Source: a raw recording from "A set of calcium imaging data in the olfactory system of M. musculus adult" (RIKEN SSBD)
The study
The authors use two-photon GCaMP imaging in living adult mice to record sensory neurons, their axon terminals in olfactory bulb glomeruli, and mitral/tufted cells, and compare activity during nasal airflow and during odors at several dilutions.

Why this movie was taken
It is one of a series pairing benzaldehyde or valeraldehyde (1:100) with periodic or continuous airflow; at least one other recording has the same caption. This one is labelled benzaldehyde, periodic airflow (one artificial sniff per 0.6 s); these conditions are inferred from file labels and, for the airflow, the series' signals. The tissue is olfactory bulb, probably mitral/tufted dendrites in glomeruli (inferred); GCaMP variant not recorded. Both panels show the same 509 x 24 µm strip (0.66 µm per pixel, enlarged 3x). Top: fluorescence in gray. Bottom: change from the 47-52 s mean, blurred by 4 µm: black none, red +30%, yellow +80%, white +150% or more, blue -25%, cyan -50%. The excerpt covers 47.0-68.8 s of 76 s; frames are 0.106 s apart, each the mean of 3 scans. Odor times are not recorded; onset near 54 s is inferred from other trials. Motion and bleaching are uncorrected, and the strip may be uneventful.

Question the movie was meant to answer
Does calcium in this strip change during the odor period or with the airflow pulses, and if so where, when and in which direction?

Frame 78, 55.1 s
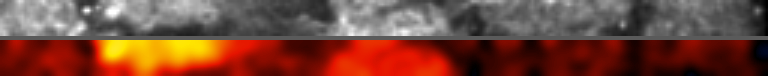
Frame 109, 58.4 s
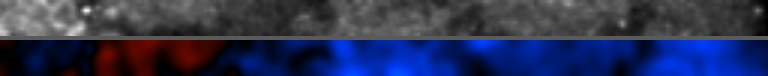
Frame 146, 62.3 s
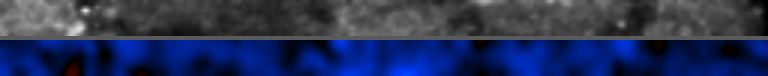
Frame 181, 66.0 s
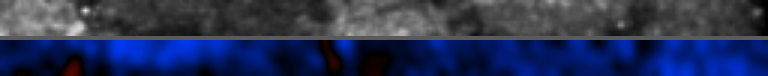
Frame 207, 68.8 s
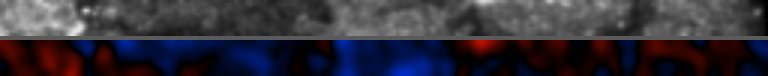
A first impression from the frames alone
The end glomerulus rebounds before its excited neighbor has gone quiet. Frames: at 60.7 s the odor-excited glomerulus is still strongly raised (roughly 45%) and the end glomerulus is near its mean. The kymograph of the end glomerulus then jumps within one or two frames to its strongest peak (about 60.8-60.9 s), straight after some of its deepest odor-period troughs (about 60.0 s). The notes put the neighbor's fall below its mean only at about 61.2 s and its steady depression at 61.7 s. Inference: a slow depression of the neighbor cannot have started the enhancement by disinhibition, which weakens the inhibitory link proposed in Notes 9-10. More likely are loss of an odor action on the end glomerulus's own receptor neurons (antagonism or inverse agonism of the airflow response), post-inhibitory rebound, or recovery of input that was not depleted. Caveat: GCaMP decay hides when the neighbor's spiking stopped, so the order is suggestive only.

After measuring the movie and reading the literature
Airflow response rebounds while neighbor's odor signal decays
In both of two benzaldehyde trials in one strip of a mouse's olfactory bulb, one patch jumped back to strong sniff-locked activity at the presumed end of the odor while an odor-excited neighbor still looked bright, but other patches recovered in the same sniff and the neighbor's activity was probably already ending, so the cause is not settled.

What could not be tested comes first: there was no receptor-terminal recording, no silencing of the neighbor and no stimulus trace, and frames average three scans. The order of fluorescence is seen; its cause is inferred.

In this strip of olfactory bulb, five glomeruli follow artificial sniffs. Benzaldehyde strongly excites the one beside the bright end glomerulus and, after a brief rise, lowers the end glomerulus. The first reader saw the end glomerulus jump back before its neighbor had gone quiet.

The pixels confirm this in 2 of 2 benzaldehyde periodic trials. In the main movie, the end glomerulus goes from +2% to +68% in one frame near 60.8 s and peaks at +81%, while the neighbor is still at +73 to +53% and crosses its mean only at 61.2 s. It is more than ordinary sniff phase: at the end glomerulus's half-rise, the neighbor is at 15-30% in earlier odor cycles but at 85% and 82% at offset. Motion and clipping are negligible.

During odor the end glomerulus rises 0.07-0.10 s late in 12 of 12 cycles; the first rebound is within 0.01 s of the airflow clock in both trials. The jump is thus the next airflow pulse, back at its normal time and about 1.65 times its pre-odor size. The overshoot survives subtraction of the dark strip between glomeruli.

Does this argue against disinhibition by the neighbor? Only partly. Its slow depression cannot start the rebound. But its calcium outlasts its activity: deconvolved drive is already falling as the end glomerulus rises, and the order changes with the assumed decay constant. Fast disinhibition remains possible. That two further glomeruli regain airflow timing in the same sniff (with the end glomerulus, 6 of 6 glomerulus-trials) suggests odor removal acting broadly.

Several results go against a tidy account. The far-right glomerulus recovers late. Glomeruli whose pulses shrink under valeraldehyde never overshoot (0 of 6). The dark strip also jumps, and all glomeruli dip before odor onset in continuous trial 137, so a flow transient may add to the first pulse. Pure inverse agonism is disfavored, because benzaldehyde excites the end glomerulus in continuous airflow.

The nearest opened paper reports mitral/tufted responses to odor decrements within a sniff (PMC6397952). What remains is the return to airflow timing and the odor-dependent pulse size, in one strip with two trials. The source paper, probably Iwata and colleagues 2017 (inference), could not be read. The result is real and repeated but modest, and does not decide the mechanism.

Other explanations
Percentages are for a contribution and overlap.
1. Fast disinhibition: loss of the neighbor's drive or of broad odor-driven inhibition (about 35%).
For: with decay constant 0.3 s, neighbor half-fall/End half-rise are 60.65/60.63 s (139) and 60.55/60.55 s (138), a check. Nonnegative deconvolution puts the neighbor's drive maximum near 60.4-60.5 s, already falling as End rises.
Against: the neighbor's drive does not end 0.2-0.3 s earlier, as the reader's refutation test asked. In ordinary odor cycles its half-fall leads the End rise by 0.13-0.20 s, yet End pulses stay small. Multi-glomerulus recovery fits broad better than one-neighbor inhibition. The reader's argument excludes the slow depression as the starter, not this fast form.
2. Antagonism or inverse agonism at End's receptor neurons (about 20%).
For: prompt return to airflow timing. Against: in continuous airflow (1 trial) benzaldehyde excites End to about +120%, disfavoring a pure inverse agonist; partial agonism or competition with airflow is not excluded.
3. Flow transient at valve switching (about 25% for the first pulse).
For: in continuous trial 137 four of five glomeruli dip by 18-30% and C by 19% near 54.7 s, before odor onset, and the last response is broad; the dark strip jumps. Against: no overshoot in 2 of 2 valeraldehyde trials, and End stays enhanced for more than one pulse.
4. GCaMP decay makes the neighbor look active (very likely contributes, about 70%). Against it as the full account: with short decay constants (0.15-0.2 s) neighbor drive still overlaps the End rise.
5. Post-inhibitory rebound or recovery of undepleted input at End (about 30%, overlaps the main account). For: fading gain. Against: 0 of 6 overshoots in suppressed glomeruli after valeraldehyde.
6. Motion, bleaching, saturation (under 3%): checks.

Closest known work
Nearest opened: PMC6397952 (passages opened). Some mouse M/T cells respond to odor concentration decrements on the scale of one sniff; adaptation, intrinsic or circuit causes are proposed. Same: output neurons responding to odor decrease. Differs: spikes and concentration steps, not airflow pulses or neighboring glomeruli. Left as new: the return to airflow timing and the odor-dependent size of the airflow pulse afterwards.
PMC8059884 (passages opened): M/T suppression nearly always comes with suppressed glutamate input. Differs: no offset rebound of airflow pulses in the passages read.
PMC3578271 (passages opened): juxtaglomerular neurons with OFF responses at odor offset. Differs: interneuron cell bodies, no airflow clock.
PMC7335155 (passages opened): antagonism in odor mixtures in receptor neurons. Differs: mixtures, not odor against airflow.
PMC13116878 (passages opened): cites earlier airflow responses in about 50% of glomeruli in axons and 80% in mitral dendrites.
PMC6597857 (abstract only): inhalation-linked dynamics across bulb cell types.

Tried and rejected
- That the order is only the ordinary phase lag: rejected (15-30% against 82-85%).
- That shared light fully explains the raised neighbor: rejected, though it explains part.
- That shared light explains End's overshoot: rejected, 1.74/1.71 after subtraction; for C it cannot be rejected.
- A general rule 'suppressed glomeruli overshoot': rejected, 0 of 6 after valeraldehyde.
- Exact order of drives: not settled. In trial 139 End half-rise minus neighbor half-fall runs from -0.15 to +0.05 s as the decay constant goes from 0.15 to 0.6 s; in 138 from 0.00 to +0.07 s for 0.3 to 0.6 s, and the 0.15 s value (+0.36) picked the second End pulse and was discarded.
- Could averaging or excerpting produce it? Frames average three scans (0.106 s), so orders finer than about 0.1 s are unsafe; the neighbor's level and the End jump span several frames and survive this. The excerpt runs past offset by 8 s, so it is not cut off. Gamma, 8-bit display and unsubtracted detector offset affect percentages, not order.

